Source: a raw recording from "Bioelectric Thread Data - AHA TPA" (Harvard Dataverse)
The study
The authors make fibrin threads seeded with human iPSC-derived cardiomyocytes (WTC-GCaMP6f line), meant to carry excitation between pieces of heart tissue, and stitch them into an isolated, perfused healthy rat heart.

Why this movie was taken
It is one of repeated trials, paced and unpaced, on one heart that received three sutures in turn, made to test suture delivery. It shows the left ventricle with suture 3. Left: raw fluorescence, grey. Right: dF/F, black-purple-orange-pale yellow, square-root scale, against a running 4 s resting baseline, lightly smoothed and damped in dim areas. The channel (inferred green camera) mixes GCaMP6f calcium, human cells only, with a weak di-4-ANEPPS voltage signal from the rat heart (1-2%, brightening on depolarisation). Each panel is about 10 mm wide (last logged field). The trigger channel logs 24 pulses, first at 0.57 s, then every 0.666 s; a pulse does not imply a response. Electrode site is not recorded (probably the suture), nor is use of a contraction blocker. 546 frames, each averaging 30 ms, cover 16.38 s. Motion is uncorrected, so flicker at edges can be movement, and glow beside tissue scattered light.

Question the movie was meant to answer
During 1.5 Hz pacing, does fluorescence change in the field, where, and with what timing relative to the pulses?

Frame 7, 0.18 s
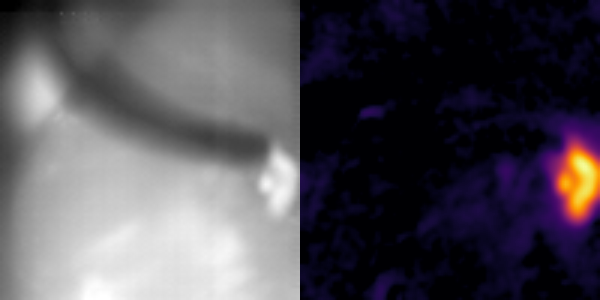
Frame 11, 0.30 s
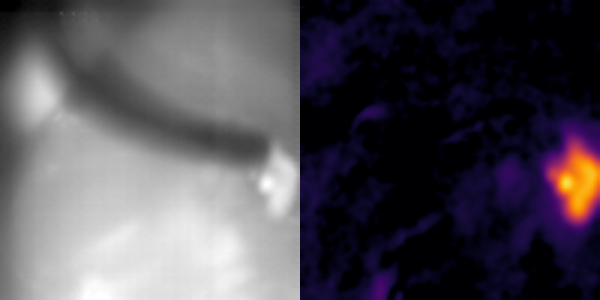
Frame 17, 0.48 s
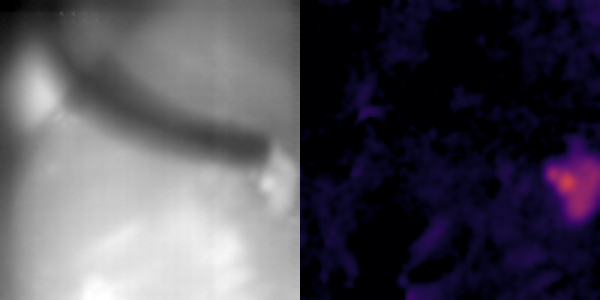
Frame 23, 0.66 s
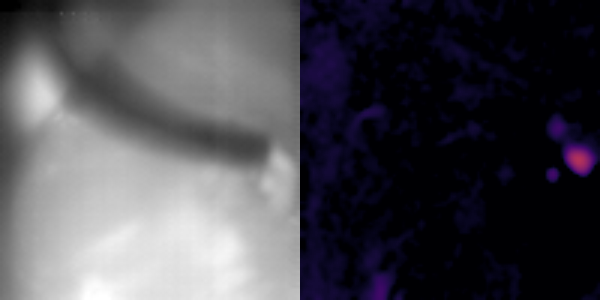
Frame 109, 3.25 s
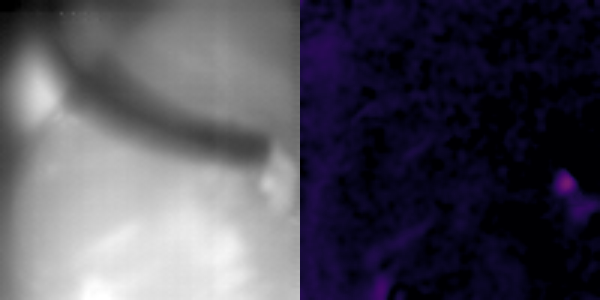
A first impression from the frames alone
A satellite islet fires only once, in sequence, probably through marginal conduction. After the 1.90 s pulse two spots, clear at 2.31 s, show one transient of about 8%. The spot nearer the patch begins with the upper part and peaks near 2.13 s, and the farther one peaks near 2.22 s. At 2.31 s the farther spot is the brighter, fitting its later timing. Neither fires clearly on any other beat. Their size, duration and order fit human cells recruited across a weak bridge or near their own threshold; a coincident spontaneous beat is possible but less likely. If general, part of a suture could be viable yet usually silent during successful pacing.

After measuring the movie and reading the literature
Mostly silent graft islet occasionally joins paced beats
Beside a patch of what are probably human heart cells, in one sutured rat heart, a separate cluster lit up on only 3 of the patch's 82 beats across four paced recordings, and the order in which its two spots lit was reversed in one recording compared with the other.

The deciding tests cannot be run here: no voltage from the islet, no electrode current or site, no unpaced view with the same framing, no histology. What follows is a confirmed event with an untested cause.

In 025 the bright patch beats on almost every 1.5 Hz pulse. Above it, across the tip of the dark band, lies a pair of spots that barely stand out. On one beat, after the pulse at 1.902 s, they rise 21-25% in the degammaed raw panel and return to silence; nothing else in their traces exceeds 1.6%. The first reader saw a real event.

'Only once' holds for that file. Across four identically framed paced recordings the islet fires on 3 of 82 patch beats: once in 025, twice in 027 (2 Hz), never in 024 (1.5 Hz) or 023 (1 Hz), with the same shape each time (r at least 0.985). Human cells are the likely source, by inference from the signal's size and time course.

The reader's route fits only partly. In 025 the near spot reaches half-maximum at 120 ms, beside the upper patch at 118 ms, and the far spot at 191 ms, though the far spot's outer margin starts early too. In both 027 events the far centre leads by 13-14 ms and the islet follows the patch by about 84-100 ms. Neither sampling phase nor scatter creates this order, but if the movie's true step is 60 ms the small lead is less certain. Direct capture in 025 and late spread in 027 would explain it; neither is tested.

Chance remains possible. All 3 firings begin within 90 ms after the patch (p = 0.0018), but the window is post hoc, and p rises to 0.035 at 250 ms and 0.09 at 350 ms. The 027 latencies agree within 1 ms and fall on that recording's two slowest patch beats. Against that, only 2 of 5 slow beats overall fire, the 025 event sits on an ordinary beat, and rate dependence is not shown (p = 0.27). I give coincidence about 30%. The rat's 3 Hz rhythm does not fit.

Averaging 30 ms could blur onsets; the display's smoothing and damping could change amplitudes. They could not make a 20% transient in the raw panel on three beats at the same pixels.

A second site at the patch's left edge also fires intermittently, once in 025 and three times in 027.

The record mentions cell shearing but not this. The nearest opened paper shows intermittent graft-to-host entrainment (PMC12477673); uncoupled graft regions and beat-to-beat changes of pattern are also known (PMC7523067). What is left is one suture's rarely recruited islet.

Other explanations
1. Spontaneous islet beats coinciding with patch beats, about 30%. For: three firings in about 65 s; order changes; mini-EHTs beat slowly by themselves (0.34 Hz). Against: 3 of 3 in the patch upstroke window and matching latencies in 027, both post hoc. Not excluded.

2. Rat-driven firing, about 5%. The rat beats at about 3.0 Hz with the islet silent, and islet onset precedes the next rat peak by variable amounts (about 0.13, 0.08, 0.04 s).

3. Motion, scatter or display artefact, under 1%.

4. Other or unresolved, about 4%.

Versions inside the best explanation, not added to the total: (a) the reader's fixed bridge entering through the near spot, about 10%: the far centre leads in 2 of 3 events and the far margin is early in the third; (b) direct stimulation alone, about 15%: fits 025, but onset in 027 is about 175-200 ms after the pulse; (c) more than one route, about 35%.

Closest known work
Nearest: PMC12477673 (opened, passages read): mini engineered heart tissues acutely implanted in Langendorff rabbit heart. Same: human iPSC tissue, acute graft, intermittent entrainment, variable delay (89 +/- 50 ms), no evidence of gap junctions, field effect proposed. Different: coupling is of a spontaneously active graft to the host. What is left as new here: one part of a graft, silent on 79 of 82 beats of the neighbouring paced graft, joining on 3, with internal order reversed between recordings.

PMC7523067 (opened, passages): hESC-CM grafts with two regions uncoupled from host and from each other, and graft activation patterns varying from beat to beat. So changing order and independent regions are already known. Different: chronic injected grafts; no normally silent islet in the passages read.

PMC4498815 (opened, passages): one epicardial patch with sub-regions of distinct GCaMP3 activation, none coupled to host. No rare recruitment in the passages read.

PMC6004416 (opened, passages): hPS-CM on fibrin microthreads; conduction velocity and connexin 43. Similar construct; no intermittent islet in the passages read.

PMC5874259 (abstract opening only): source-sink mismatch and functional block, the general principle.

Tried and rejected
Motion or bright edge: rejected. Rat drive: rejected as main cause on timing. A fixed near-to-far sequence: 1 of 3 events only. 'Slow patch beats trigger the islet': 2 of 5 slow beats, and 1 of 3 events is on an ordinary beat. Rate dependence: not shown, p = 0.27. Spontaneous beats in unpaced 018: none identified; the rise at 11.3 s is a step that does not relax, and changes at 7.3 and 15.2 s look like movement; framing differs, so weak evidence. Order as a sampling artefact: not produced by any sampling phase or by scatter subtraction. All 546 decoded frames are distinct as images and no frame repeats its predecessor; this does not contradict the background's 'about 273 distinct', since encoding can make repeats differ. If the effective step is 60 ms, the 13-14 ms lead in 027 is less certain; the 71 ms lag and the difference in order between 025 and 027 are less exposed. Second-site traces depend on regression or on subtracting ordinary beats, so amplitudes are approximate.

